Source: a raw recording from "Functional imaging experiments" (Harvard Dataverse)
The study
27 tethered flies, each expressing GCaMP6s and tdTomato in one mushroom body output neuron type (MBON03, MBON04 or MBON22), were imaged in five 5-min trials: alone, before, during, 1 h after and 2 h after a second fly entered the arena. Housing (single or group) is inferred from file labels.

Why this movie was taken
It is trial 4 of 5 for one fly, inferred single-housed, with the second fly still present; the alone trial is its control. The adult female is head-fixed on an air-supported ball. Single-plane two-photon imaging of MBON04 (MBON-beta'2mp-bilateral) neurites. One field, three panels: top, green, GCaMP6s (calcium); middle, GCaMP6s dF/F, black (0 or less) to pale yellow (1.5 or more), F0 being each pixel's 20th percentile in this movie; bottom, magenta, tdTomato (calcium-insensitive). 0.311 µm/pixel; orientation unknown. 300 frames, 1.00 s apart, each averaging 8 raw frames; aligned on tdTomato and smoothed. No timed stimulus; walking and encounters are not shown. Focal drift, deformation and bleaching are uncorrected, so changes shared with tdTomato may not be calcium. The authors excluded the first minute because laser onset appeared to affect fluorescence. Brightness is not comparable between movies.

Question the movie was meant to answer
Does calcium in MBON04 neurites change over these 5 min with another fly present, and if so when and where, beyond changes shared with tdTomato?

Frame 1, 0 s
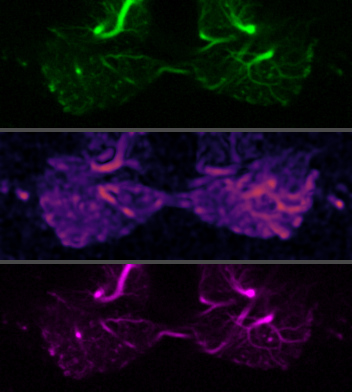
MBON04 neurons carry the output of the mushroom body's β'2mp compartment. There, Kenyon cell axons relay mainly odour information to MBON dendrites, and local dopamine adjusts those synapses according to experience and internal state. Other work describes this type as glutamatergic, one cell per hemisphere, with sparse dendrites in β'2mp and dense axonal arbors in both hemispheres (PMC4273437). Activating groups of MBONs that include it causes avoidance and suppresses sleep (PMC4273436), so its own share of those effects is less certain. Depolarisation admits calcium through voltage-gated channels and receptors, and GCaMP6s reports it over about a second or more, so single spikes are lost here and only sustained or clustered activity should show. The trial asks whether an hour with another fly leaves this output fluctuating, and whether both sides change together.

Two fine, leafy arbors face each other across the midline, joined by a thin commissural neurite, with thicker primary neurites entering them. Such dense bilateral arbors are probably largely axonal, and each may hold branches of both MBON04 cells, but this plane cannot separate axon from dendrite or one cell from the other.

GCaMP6s is already above its low baseline in both arbors, most strongly in the branches of one hemisphere, while the commissure stays weak. This may be raised calcium, but the trial starts with laser onset, a period the authors excluded, and bleaching or a focal shift could also lift it. tdTomato shows the same branches, but one frame cannot reveal whether it changes with GCaMP6s.

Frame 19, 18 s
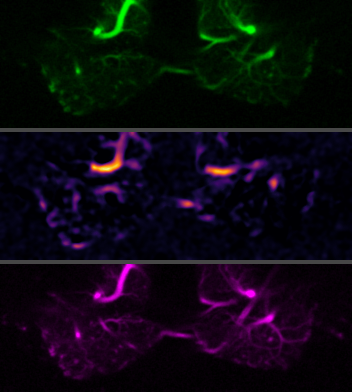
Calcium in both MBON04 arbors is probably falling back toward baseline. GCaMP6s first climbs further on both sides, most in the branches of the hemisphere that started stronger, and peaks at about 1 s. Both then decline together: by 9–10 s each arbor has lost roughly two thirds of its peak rise, the weaker one is low by 12–13 s, and both are near their floor by 18 s. tdTomato dims only slightly in those fine branches, so focus loss or bleaching alone cannot explain the diffuse fall. GCaMP6s normally releases calcium within a few seconds, so a decline this long suggests that firing waned gradually while pumps and exchangers cleared calcium. Laser onset is a likely trigger, or may have altered GCaMP6s itself: this fly's alone trial opens with the same high start and slow decay, so nothing here ties it to the other fly.

The hot stretches on the thick neurites and commissure behave differently: they strengthen by 9 s, dim at 12 s and return by 18 s on both sides together. tdTomato shows the commissure and nearby neurites shifting slightly, so tissue movement is the likelier cause than local calcium entry.

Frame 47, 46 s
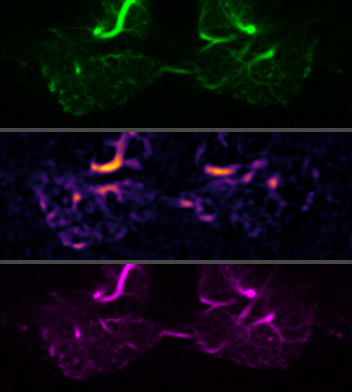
Calcium in both MBON04 arbors rises again, probably from a fresh burst of firing. The fine branches are quiet from 18 to 31 s. At 32 s GCaMP6s jumps by about a quarter in the right-hand arbor and more weakly in the left, while the brain is already held in a displaced position: tdTomato shows nearly the same distorted arbors and dimmer thick neurites at 31 s, when the arbors were still quiet. The rise therefore starts before the brain moves back at 33 s. It stays diffuse on both sides at 33–40 s, strongest in the right-hand arbor and weak along the commissure. That arbor fades from 41 s and is near baseline at 46 s, while the opposite one, raised less, keeps a faint residue. Shared timing with unequal size suggests common input, or firing carried by axons into both hemispheres, with different local gain or a different sampled depth.

At 37 s tdTomato shows nearly its 23 s pattern, when the arbors were quiet, so displacement alone cannot explain the rise. A movement bout may have accompanied this activity, but behaviour is not shown. A single laser-onset transient would not easily explain a second rise, though this is still the excluded minute.

The thick-neurite hot stretches keep switching with small shifts, supporting the movement explanation.

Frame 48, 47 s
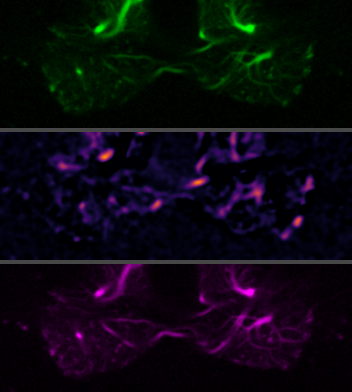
The brain appears to shift or deform within this second, bringing a different slice of the MBON04 neurites into the plane; no new calcium event is evident. tdTomato, which does not sense calcium, changes along with GCaMP6s: the commissure becomes more arched, the thick primary neurites on both sides change in outline and brightness, and straighter branches come into view in the left arbor. The hot stretches of the previous second vanish and others appear where tdTomato also shows neurites newly in place, much faster than calcium would normally redistribute along a neurite. Alignment cannot correct such out-of-plane or uneven movement. Muscle contraction during walking, struggling or proboscis extension probably pulled on the brain, but behaviour is not shown.

The fine branches show no diffuse rise on either side. The faint residue in the lower left arbor weakens, which fits continued calcium clearance, but the plane shift could equally explain it.

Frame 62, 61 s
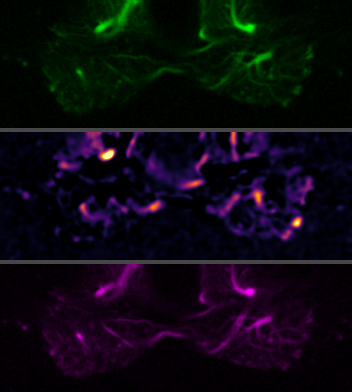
MBON04 calcium stays near its low level in both arbors until the last second of this interval, when the right arbor begins to rise, while the brain moves between two resting positions. Around 52 s the left thick neurite becomes bright and continuous in GCaMP6s and tdTomato alike, and holds that form through 57 s. By 58–59 s both markers show it faint and blurred again, and the arched commissure and straighter branches of 47 s return. Each position lasts several seconds, so sustained changes in posture or muscle tension, or slow movement within the head, are likelier than a brief twitch.

The strongest hot stretches follow these switches. Because F0 is set pixel by pixel, a neurite entering a usually empty spot looks like a large rise; the midline haze at 59–61 s is probably out-of-focus neurite.

Fine branches show only faint, patchy signal through 60 s, including a weak left-arbor rise at 52 s that coincides with the shift. At 61 s the right arbor becomes nearly a fifth brighter in GCaMP6s than at 60 s, the left less than a tenth, with tdTomato almost unchanged and the brain still displaced. This is probably the start of a small calcium rise, led by the right side and not caused by a change of plane. Low dF/F before it does not rule out steady firing.

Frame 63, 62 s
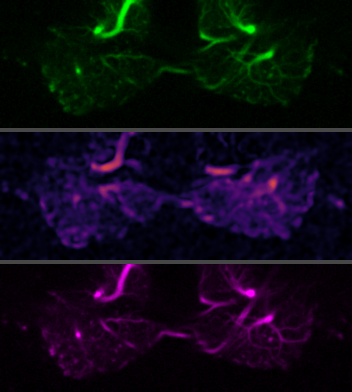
MBON04 calcium continues to rise across both arbors, now that the left has joined the right, which had begun a second earlier. The brain also snaps back to its other resting position within this second, so movement and calcium overlap, but the earlier start means that the return did not begin the rise. The movement is clear: the left thick neurite becomes bright and continuous again in both GCaMP6s and tdTomato, as it was at 52–57 s, and the commissure shifts. The isolated hot stretches of 61 s vanish, which is too fast for GCaMP6s to release calcium from such high levels and so fits displacement.

What differs from the earlier visits to this position is a low, diffuse GCaMP6s rise filling the fine branches on both sides, somewhat stronger on the right, and reaching into the commissure. tdTomato sharpens some branches but shows no equally widespread brightening. Shared input to both hemispheres, or firing carried along axons that cross the midline, could raise calcium this way, and GCaMP6s is fast enough to report it. Better focus may still exaggerate the jump; a rise that persists or grows while tdTomato holds steady would favour calcium.

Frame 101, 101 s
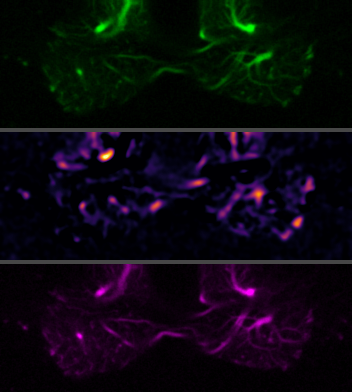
Calcium in both MBON04 arbors rises and falls in a discrete episode, then in a second, shorter one, probably as bursts of firing shared across the hemispheres. The rise at 62 s grows to a peak at 64–66 s, about 60% above baseline in the right arbor and about 40% in the left. Both are still strongly raised at 68–70 s, much weaker by 75 s and quiet at 81–87 s. At 68 and 81 s tdTomato shows almost the same neurites, only slightly dimmer at the later time, so focus cannot easily explain the difference. This favours calcium, and comes after the excluded minute.

The second episode starts at 89 s and peaks at 90–91 s. The right arbor fills diffusely to nearly 50% above baseline, including its thick curved branch, and the left to about half that; by 93 s most of the right-hand signal has gone. tdTomato at 91 s matches its quiet 76 s layout, so this too is probably calcium. A weaker rise follows on both sides at 96–97 s.

The brain is displaced at 82–84 s and again from 99 s, when both markers show the left thick neurite faint and split and the commissure arched. Neither move brings an immediate burst. The thick-neurite hot stretches stay strong at 81 s and around 93 s while the arbors are quiet or fading, so they mainly mark brain position. What triggers either episode is unknown.

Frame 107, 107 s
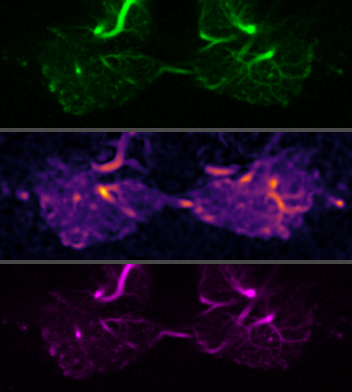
Calcium in both MBON04 arbors rises in a new episode, probably from renewed firing reaching both hemispheres. At 102 s GCaMP6s rises diffusely in the right arbor and more weakly in the left, while tdTomato still shows nearly the 101 s layout. This rise therefore precedes the main displacement, which comes at 103 s, when the left thick neurite becomes continuous in both markers and the left arbor looks evenly filled. Whether the left truly lags is unclear, because the shift overlaps its growth.

The right arbor weakens through 104–105 s, then strengthens again at 106–107 s with the left and the commissure, suggesting two closely spaced bursts with unequal gain. tdTomato shows no matching brightening of the fine branches, favouring calcium. The left arbor's straight branch and the right's thick curved branch also gain nearly 40% over the similar quiet layout at 76 s, while tdTomato there barely changes, so calcium rises in these larger branches too. The left primary neurite gains almost nothing.

As at 61–62 s, activity begins just before a return to this position, so a shared link to movement or arousal is plausible, but the return itself is not the trigger and behaviour is unseen.

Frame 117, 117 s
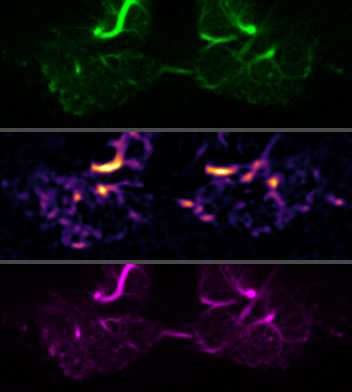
Calcium in both MBON04 arbors falls back toward baseline after fluctuating for several more seconds, ending an episode that lasted about 12–13 s. GCaMP6s peaks at 108 s, about 60% above baseline in the right arbor and about 40% in the left, dips on both sides at 110 s, and rebounds on both at 111–112 s. It then drops: by 114 s both arbors have lost much of the rebound, along with the commissure, and the right is low by 116–117 s. Repeated peaks shared by the two sides suggest a train of bursts, and the final drop over a few seconds fits its ending, with calcium pumped out and GCaMP6s unbinding. No clear left–right difference in timing remains here.

A small displacement accompanies the drop: from 112 s the thick-neurite hot stretches intensify as the arbors fade, and the left arbor becomes patchy. tdTomato stays as bright or brighter in the arbors through 117 s, so focus loss does not explain the decline; this plane may even prop up the left arbor's faint residue. The layout resembles the quiet one at 81 s, so this position alone does not raise the arbors' signal.

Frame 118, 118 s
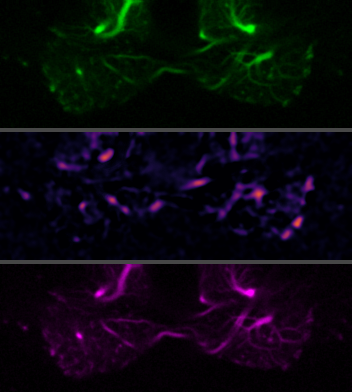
The brain shifts again within this second, bringing a different slice of the MBON04 neurites into the plane, and no new calcium burst accompanies it. GCaMP6s and tdTomato change together: the left thick neurite dims and separates from its bright end, the commissure arches, and straighter branches appear in the left arbor, much as at 47 s. The strongest hot stretches of 117 s disappear faster than GCaMP6s would normally release calcium, so they mainly marked neurite position.

Fine branches stay low on both sides, and the left arbor's patchy residue weakens, through continued clearance or the new plane. Several spots rise along the right arbor's outer edge, but tdTomato shows structures there too, so local calcium entry is not established.

Like those at 47 and 101 s, this shift brings no immediate burst, whereas the shifts in the opposite direction at 62 and 103 s overlapped rises. If movement is linked to this output, displacement alone is probably not sufficient; the kind of movement or the fly's state may matter.

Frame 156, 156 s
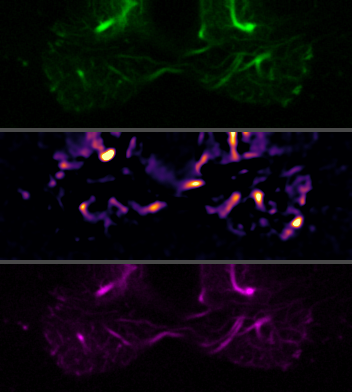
MBON04 output stays mostly quiet here, apart from one brief calcium burst near the end, while the brain moves repeatedly between two resting positions. The left thick neurite is continuous in GCaMP6s and tdTomato at 124, 137 and 143 s, but short and blurred at 131, 150 and 156 s. The same hot stretches, including the midline haze, return with each position, as expected if the same neurites re-enter the plane. By 156 s the displacement goes further than at 118 s, so their greater strength need not mean more calcium.

Until 152 s the fine branches do not fill clearly; the left arbor's patchy signal at 124 s is weak and could be the tail of a small event or a plane change. At 153–154 s GCaMP6s fills both arbors diffusely, reaching about 35% above baseline on the right and over 20% on the left. tdTomato matches the quiet 143 s layout, so this is probably a short burst of firing. It begins with the brain at rest in the continuous position, before the displacement that starts at 155 s, and by 156 s it has largely gone.

Returns to the continuous position by 124 and 137 s brought no clear burst, which weakens the directional link suggested at 118 s. Movement and calcium bursts therefore seem separable, perhaps depending on arousal or input that this trial does not show.

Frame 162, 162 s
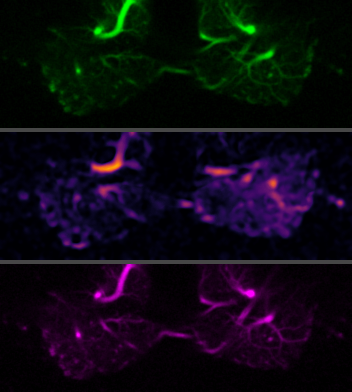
Calcium in MBON04 is probably starting to rise again, most convincingly in the right arbor, a few seconds after the brain returns to its other resting position. That return comes at 158 s, when GCaMP6s and tdTomato both show the left thick neurite becoming continuous and the commissure flattening. A faint, diffuse GCaMP6s signal appears in both arbors at once, but it weakens by 160 s, so it could be a small calcium event or simply the new plane.

At 161–162 s the right arbor's fine branches fill more evenly, while tdTomato keeps nearly the same layout and shows no matching brightening. Renewed synaptic drive or firing would explain this. The left arbor remains patchy, through weaker input or a different sampled depth. The thick-neurite stretches also strengthen at 161 s, but slight realignment may contribute.

This again places activity near a return to this position, though the quiet returns by 124 and 137 s argue against a fixed link. Persistence would strengthen the calcium reading.

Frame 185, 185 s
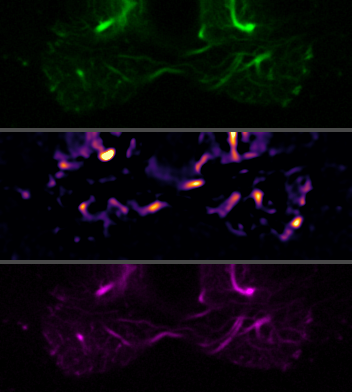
The right MBON04 arbor sustains a calcium rise that both arbors then share, so the rise suspected at 162 s was probably real. At 163–164 s the right is strongly raised and the left more weakly, although the brain is briefly displaced; both exceed their level in the similar displaced layout at 156 s. By 166 s the left has fallen back while the right stays diffusely high. Both then climb to a second, larger peak at 167–169 s, about 55% above baseline on the right and over 30% on the left, filling both arbors and the commissure. The signal fades from 170 s, and by 177 s both sides are nearly quiet.

Position is unlikely to explain this. tdTomato shows nearly the same layout at 166 and 177 s, and again at 171 and 179 s, yet the arbors are more active at the earlier time of each pair. The left's drop while the right holds suggests that calcium can be partly separate between hemispheres within one episode. Local input onto the axons is possible: other work finds synapses from another MBON concentrated on one part of MBON04's axonal arbor (PMC7909955). Unequal sampling depth could also hide a weak left response.

By 185 s the brain has shifted to its other position: both markers show the left thick neurite broken up and the commissure arched. The remaining hot stretches follow displaced neurites, and the fine branches show no burst.

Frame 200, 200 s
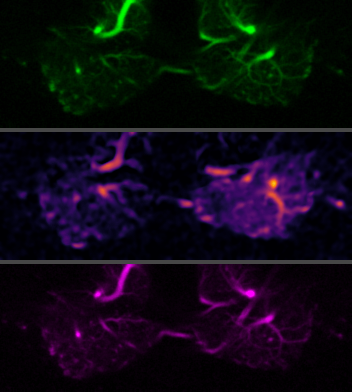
Calcium in the right MBON04 arbor starts a new episode that the left joins more weakly, probably through fresh synaptic drive or firing. The fine branches are quiet at 190–193 s, although the brain has already returned to the position where the left thick neurite is continuous. By 195 s it is back in the arched-commissure position, and the right arbor shows a faint diffuse GCaMP6s rise absent from the similar layout at 185 s. By 197 s, with the continuous position restored, both arbors are weakly raised, and by 200 s the right is strongly filled, including a thicker curved branch.

tdTomato shows nearly the same neurites at 193 and 200 s without matching brightening, which favours calcium. The hot commissure end was already present at 190–193 s, so it mainly marks position.

Because the rise probably begins before the return, as at 102 s, entering that position is unlikely to trigger it; a shared arousal or motor state could drive both. The right-hand lead recurs, as at 166 s, suggesting partly separate input, although unequal sampling depth remains possible.

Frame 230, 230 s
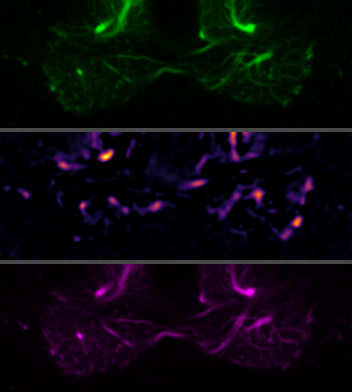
Calcium in both MBON04 arbors returns to baseline as the 200 s episode ends, and output then appears quiet despite continued brain movement. At 205 s GCaMP6s still fills the right arbor diffusely, though more weakly, and the left is patchy. By 210 s only a faint right-hand haze remains, and by 215 s the fine branches are nearly dark. Decay over roughly 10 s is slower than GCaMP6s usually needs after a single brief burst, so drive or firing probably tapered while calcium was cleared.

tdTomato shows almost the same layout at 200, 205, 215 and 225 s, so position cannot explain the loss. The right arbor's curved branch dims across these matched views, so its 200 s signal probably included calcium. The thick neurites instead become hotter at 215 s, consistent with slight displacement.

The brain is partly displaced at 210 and 220 s, returns at 215 and 225 s, and is displaced further by 230 s, with no diffuse burst seen. This again separates movement from calcium activity, although brief responses could be missed.

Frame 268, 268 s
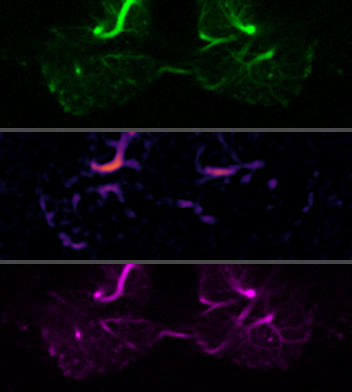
MBON04 output stays mostly quiet from 230 to 268 s, except for a brief, right-sided calcium rise during a large brain displacement. GCaMP6s and tdTomato both show the left thick neurite continuous at 236, 249 and 268 s, and short and blurred at 255 and 262 s. At 243 s the brain sits in between, and the hot stretches typical of both positions appear together but weakly. That blend is what partial displacement would produce, and it strengthens the view that they mainly mark position.

At 244–245 s, as the brain reaches its furthest displacement, the right arbor rises to about 25% above baseline while the left barely changes. The rise stays visible as diffuse right-arbor signal at 246–248 s, when the brain returns, and fades by 249 s. The right arbor is about a fifth brighter at 248 s than in the similar layout at 240 s, with tdTomato unchanged. A small, short burst confined mainly to the right side is the likeliest reading, although the plane change makes its size uncertain.

Synaptic drive or firing has otherwise probably waned, although bleaching could lower late signals. The displacements around 255 and 262 s and the returns that follow bring no burst, which again separates movement from activity even though this event coincided with a move.

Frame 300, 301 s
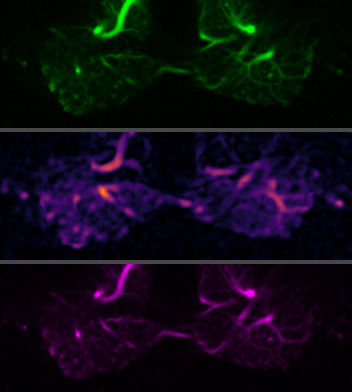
MBON04 ends the trial in a new calcium episode, probably from renewed firing in both hemispheres after about 75 s of mostly quiet output. At 279 s the right arbor has only a faint haze, and both arbors are dark at 286–287 s. At 288 s the right arbor jumps to about 30% above baseline, with the left weaker, as the brain shifts slightly. The right then fluctuates, peaking at about 44% at 294 s and dipping at 296 s during a partial displacement, while the left builds more gradually until, by 301 s, both arbors are raised about equally, along with the commissure. tdTomato shows nearly the same neurites at 268 and 301 s, without brightening, so neither position nor focus readily explains the rise. The late recovery also argues that bleaching had not hidden all activity.

Between those matched times the left straight branch and right curved branch gain about 40%, as much as the fine arbors, while tdTomato there stays the same. The left primary neurite does not change, suggesting that calcium rises mainly in the arbors and their branches.

Shared peaks and dips within the last 13 s look like a train of bursts, though movement at 296 s may deepen one dip. Calcium therefore fluctuates in recurring episodes, often right-biased, but linking them to the other fly requires behaviour.

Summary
MBON04 neurons carry the mushroom body's β'2mp output. Kenyon cells drive their sparse dendrites through synapses that dopamine adjusts, and dense axons carry the output into both hemispheres (PMC4273437). Depolarisation lets in calcium, which GCaMP6s reports over seconds. Here, calcium rises in recurring episodes in the fine arbors of both hemispheres. It is high at the start, peaks at about 1 s and falls by 18 s, then rises again from 32 to about 42 s; both events lie in the excluded minute. Longer episodes follow at about 61–73, 102–115, 161–176 and 195–210 s, and from 288 s to the end. Shorter ones come at 89–92 and 153–155 s, and a weak, right-sided one at 244–248 s. The longer episodes last 10–15 s and contain several peaks, so they probably reflect trains of bursts. Output is mostly quiet at 118–152, 212–243 and 249–287 s. Meanwhile the brain moves between two main positions roughly every 10 s, carrying primary neurites in and out of the plane. Those displacements produce most of the strongest hot stretches, as at 61, 117 and 185 s.

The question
Yes, calcium probably changes, mainly as diffuse rises in both fine arbors and their larger branches, often stronger on the right and sometimes reaching the commissure. The peaks are about 35–60% above baseline on the right and 20–45% on the left, apart from the weak event at 244–248 s. The best evidence is matched tdTomato layouts with different GCaMP6s: active at 68 s but quiet at 81 s, active at 91 s but quiet at 76 s, active at 154 s but quiet at 143 s, active at 200 s but quiet at 215 s, and quiet at 268 s but active at 301 s. Hot stretches on the primary neurites are mostly displacement. Small events and left–right differences remain uncertain because of focus changes.

Nothing suggests that the other fly causes these episodes. The same fly's alone trial shows similar right-biased episodes. After the first minute its right arbor spends about 39% of the time more than 20% above baseline, against about 31% here. One fly and unseen encounters cannot exclude a subtler effect.

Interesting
The right arbor often rises first or stays high longer (61, 166, 195 and 244 s), and is usually the stronger. The bias is also present in the alone trial, so it belongs to this fly or this imaging plane and not to the social setting. Local input onto MBON04 axons, which other work finds concentrated on part of the arbor (PMC7909955), could make the two sides partly separate. Confidence is low, since sampling depth may differ. Fast volumetric imaging of both arbors, with tdTomato correction, would test it.

Calcium and brain movement overlap but come apart. Rises at 32, 61 and 102 s begin late in a displacement, before the brain moves back, so the return does not trigger them. Yet the bursts at 89 and 153 s begin outside displacements, and most displacements bring no burst. A shared arousal or motor state might influence both; elsewhere, dopaminergic neurons of the mushroom body track walking bouts (PMC10168698). I am fairly sure they are separable, but unsure of any link. Synchronised walking, proboscis and encounter records would test this, including in alone trials.

Between 268 and 301 s the arbors and their larger branches rise by about 30–45% while the left primary neurite does not change. Calcium entry may be concentrated in the arbors, or the primary neurite's small surface-to-volume ratio may dilute it. Confidence is moderate that the difference is real and low on its cause. Motion-corrected volumetric imaging alongside a voltage indicator could distinguish local calcium entry from spread of depolarisation.

